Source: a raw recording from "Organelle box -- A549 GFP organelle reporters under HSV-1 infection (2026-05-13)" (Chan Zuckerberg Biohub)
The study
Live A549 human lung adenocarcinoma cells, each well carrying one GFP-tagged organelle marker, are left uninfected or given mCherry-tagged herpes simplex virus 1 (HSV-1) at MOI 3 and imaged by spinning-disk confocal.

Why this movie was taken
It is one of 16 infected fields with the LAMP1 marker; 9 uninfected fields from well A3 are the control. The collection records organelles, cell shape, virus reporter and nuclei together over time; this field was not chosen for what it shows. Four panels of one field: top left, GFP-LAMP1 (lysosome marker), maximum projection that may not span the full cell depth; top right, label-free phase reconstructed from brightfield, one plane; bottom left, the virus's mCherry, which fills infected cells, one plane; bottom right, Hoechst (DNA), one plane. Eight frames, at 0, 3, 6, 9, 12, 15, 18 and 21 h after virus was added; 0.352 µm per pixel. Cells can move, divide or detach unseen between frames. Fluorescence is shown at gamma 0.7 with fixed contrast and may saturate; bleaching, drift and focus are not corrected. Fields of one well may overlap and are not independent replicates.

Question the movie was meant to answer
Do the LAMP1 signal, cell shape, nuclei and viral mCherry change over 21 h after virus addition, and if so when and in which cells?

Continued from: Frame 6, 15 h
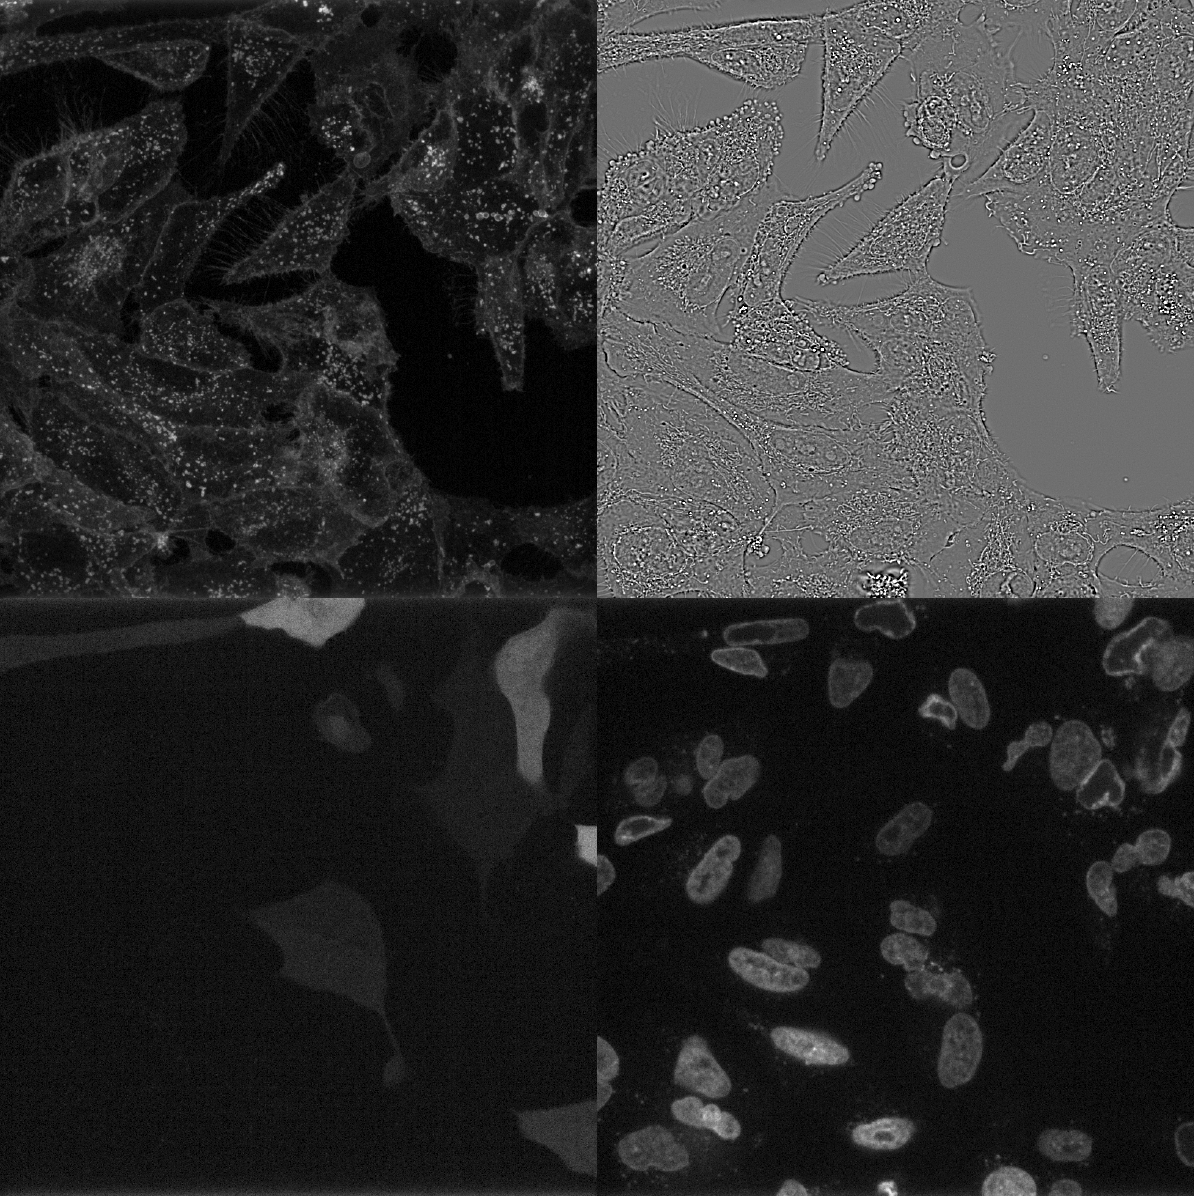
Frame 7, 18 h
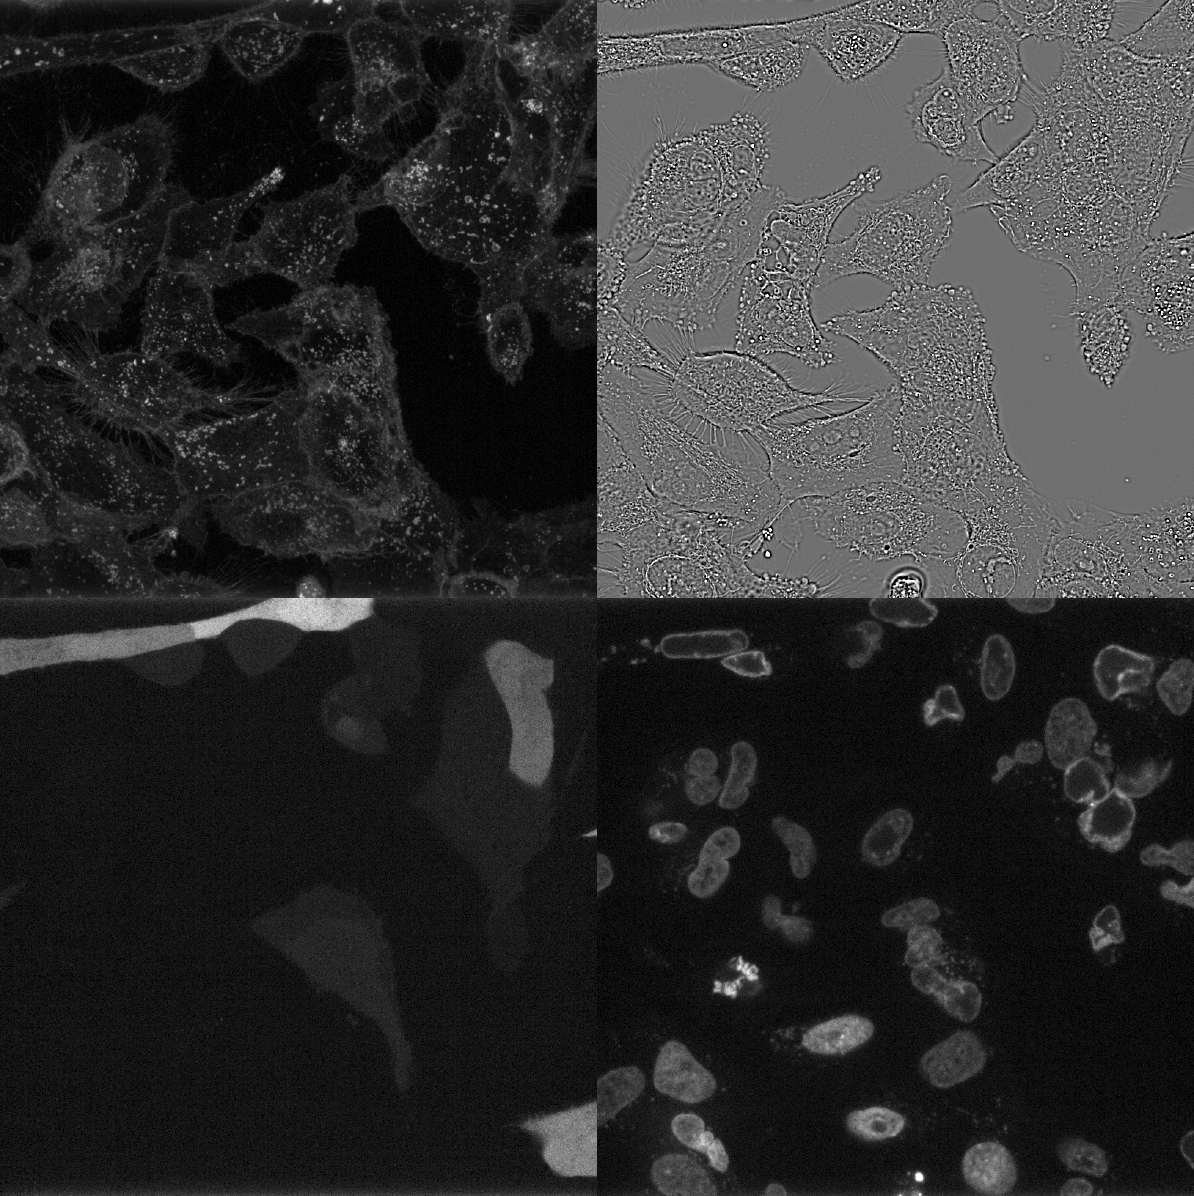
Viral expression is reaching more cells, and reporter-negative retraction now appears to have several causes. Two upper-sheet cells that were wedge-shaped without mCherry at 15 h are now weakly positive; one has a DNA-rimmed nucleus, already lined at 15 h, the other a dim, crumpled one. Their retraction may therefore have been an early effect of infection. By contrast, a central wedge cell has spread again and stays negative, so retraction can be reversible. Next to it, another negative cell has filled with large vacuoles.

A negative cell in the lower sheet has drawn in, leaving fibres anchored around it, while its DNA has condensed into a bright, ragged ring. This fits prometaphase, and uninfected cells retract in the same way as they divide, though abnormal chromatin collapse remains possible.

The elongated top cell's mCherry has risen sharply, and upper-right nuclei show clearer peripheral DNA, consistent with replication compartments enlarging. A spindle-shaped cell at the gap, negative at 15 h, is now weakly positive and has contracted into a granular body with a small, rimmed nucleus. At the lower border a small refractile body with compact DNA persists.

LAMP1 stays punctate, but a weakly positive upper-right cell contains several ring-like vesicles, probably swollen late endosomes or lysosomes; similar rings existed at 15 h.

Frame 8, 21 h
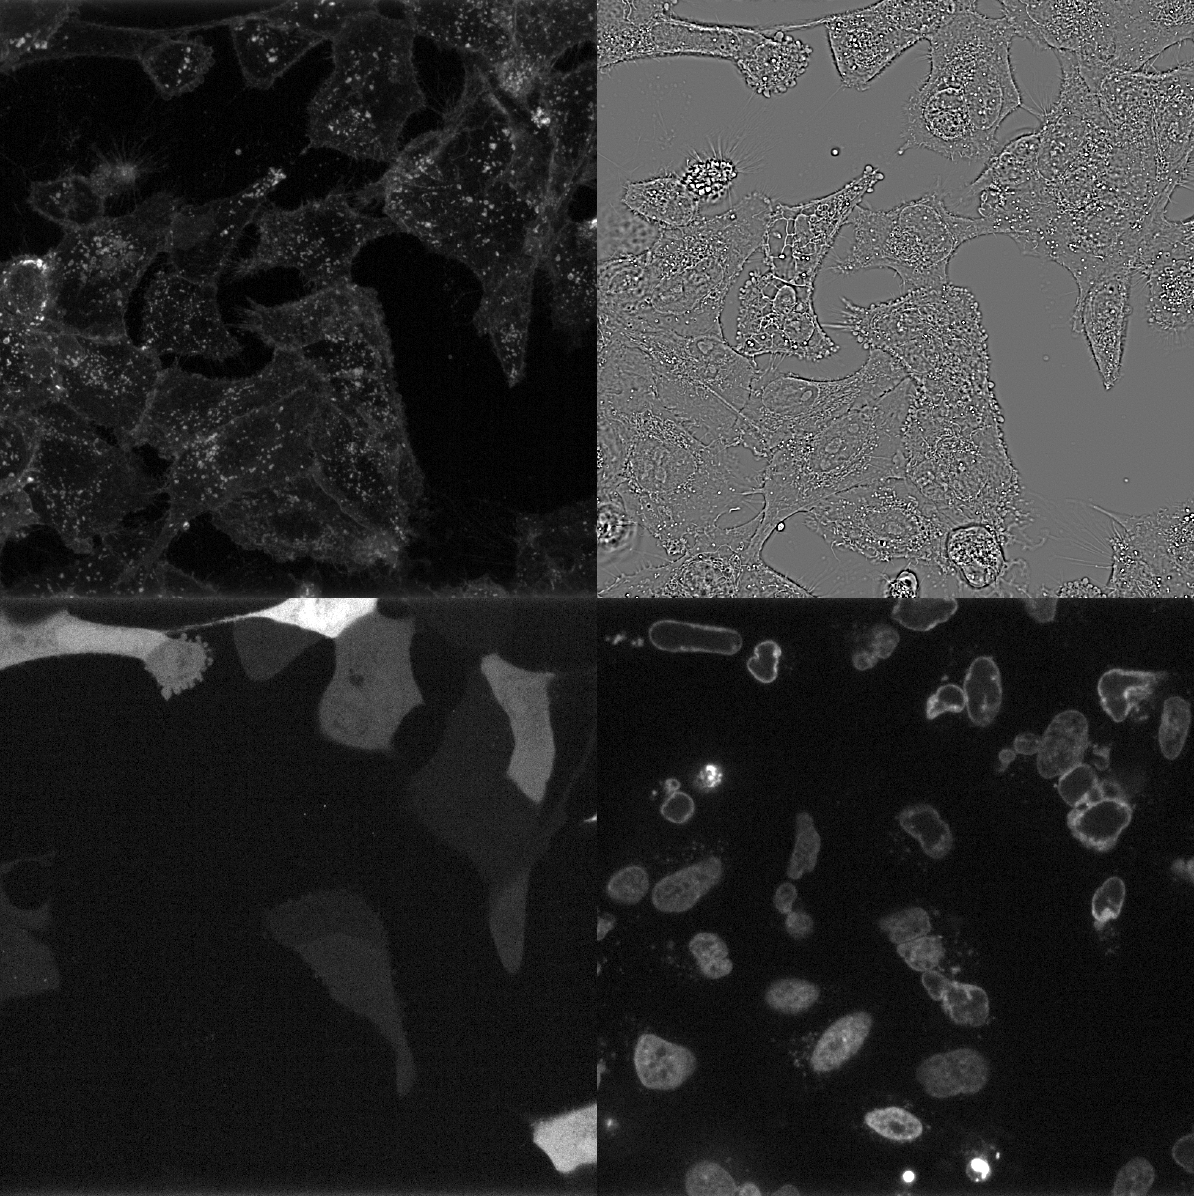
Viral expression is still rising, while cell death and division both occur in reporter-negative cells. mCherry has increased sharply in two retracted upper-sheet cells, now respread into one evenly filled outline containing an oval DNA-rimmed nucleus and a crumpled one; they may have fused, though overlap is possible. The cell at the gap has extended again as its mCherry rose about sixfold, so retraction is reversible even during productive infection. Next to the elongated top cells, a wedge cell that turned weakly positive at 18 h is now about seven times brighter and blebbing around a rimmed nucleus, and weak reporter has appeared at the left edge.

The ragged DNA ring is gone and two smooth nuclei with similar DNA signals flank its site, probably daughters, supporting my prometaphase reading.

Elsewhere, two more mCherry-negative cells have condensed, very bright DNA, probably dying, besides the body persisting at the lower border; undetected infection remains possible. One lies where a negative upper-left group with about four nuclei has collapsed, leaving it beside a small cell with a hollow, rimmed nucleus. Central negative cells still hold large vacuoles.

LAMP1 forms a bright rim around one left-edge nucleus, where mCherry is absent, but stays punctate in most cells, with no consistent shift that tracks reporter level.

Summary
HSV-1 delivers its DNA to the nucleus, where viral genes are expressed and the genome is copied; the mCherry reporter becomes visible only after enough protein has accumulated. These A549 cells stayed motile and without visible reporter through 6 h. Faint mCherry appeared at 9 h in a cell at the field's margin, an already abnormal edge cell and, barely, a cell with a hollow nucleus, then in several more at 12 h. It strengthened at different rates and spread to more cells by 21 h, while many stayed negative.

Several positive cells had hollow nuclei with DNA pushed to the rim, as expected when replication compartments expand. Some cells lost spread area from 9 h, and by 15 h much of the upper sheet had retracted, trailing fibres. Some cells, including positive ones, later spread again. At 21 h one positive cell blebbed and several negative cells looked dead or dying; negative cells had probably divided between 6 and 9 h and between 18 and 21 h. Lysosomes carrying LAMP1 stayed mainly as scattered puncta, with local clustering or swelling.

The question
The movie answers this partly. mCherry clearly changes: not visible at 0–6 h, faint in about three cells at 9 h, clear in several at 12 h, and stronger at 15–21 h. Nuclei change in many positive cells, with DNA rims from 12 h; a conservative measurement at 15–21 h found rims in 7 of 37 nuclear outlines here and in none of 166 in three uninfected fields. A few reporter-negative nuclei also look rimmed or crumpled. Cell shape changes strongly: cell-free area rose from about 12% at 6 h to 28% at 21 h, and two other infected fields also opened after 6 h, whereas the three control fields ended with less open area than they began. Infection of the well thus probably drives the net retraction, though individual negative cells may retract for other reasons. LAMP1 shows no consistent change tracking reporter level; its mean signal fell 44% here and 30–41% in controls, so the dimming is not specific to infection. With one well per condition, overlapping fields, 3 h gaps and varying focus, cause and exact timing remain open.

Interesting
1. Some nuclei became rimmed before mCherry was detected (lower right, 12 h; an upper-sheet wedge cell, 15 h), both turning positive in the next frame. Replication may begin before the reporter is visible. Moderately sure. Test: image ICP4 or ICP8 with mCherry every 15 minutes, with and without acyclovir.

2. At 21 h a left-edge nucleus has a bright LAMP1 rim and lies in a gap in weak mCherry. A negative cell may sit inside a positive one, within a LAMP1-bearing vacuole as in entosis, although overlap or perinuclear lysosomes could look the same. Low confidence. Test: z-stacks with a membrane dye, and ROCK inhibition.

3. Condensed, very bright DNA occurred in reporter-negative cells at 15–21 h. They may have died before making reporter, responded to infected neighbours, or died from imaging stress; similar bodies at 6–9 h here, and both dying-looking and mitotic cells in uninfected fields, argue for a background of both. Death is likely for most, its cause uncertain. Test: UV-inactivated virus, with a caspase sensor and viral-genome FISH, counted against more control fields.

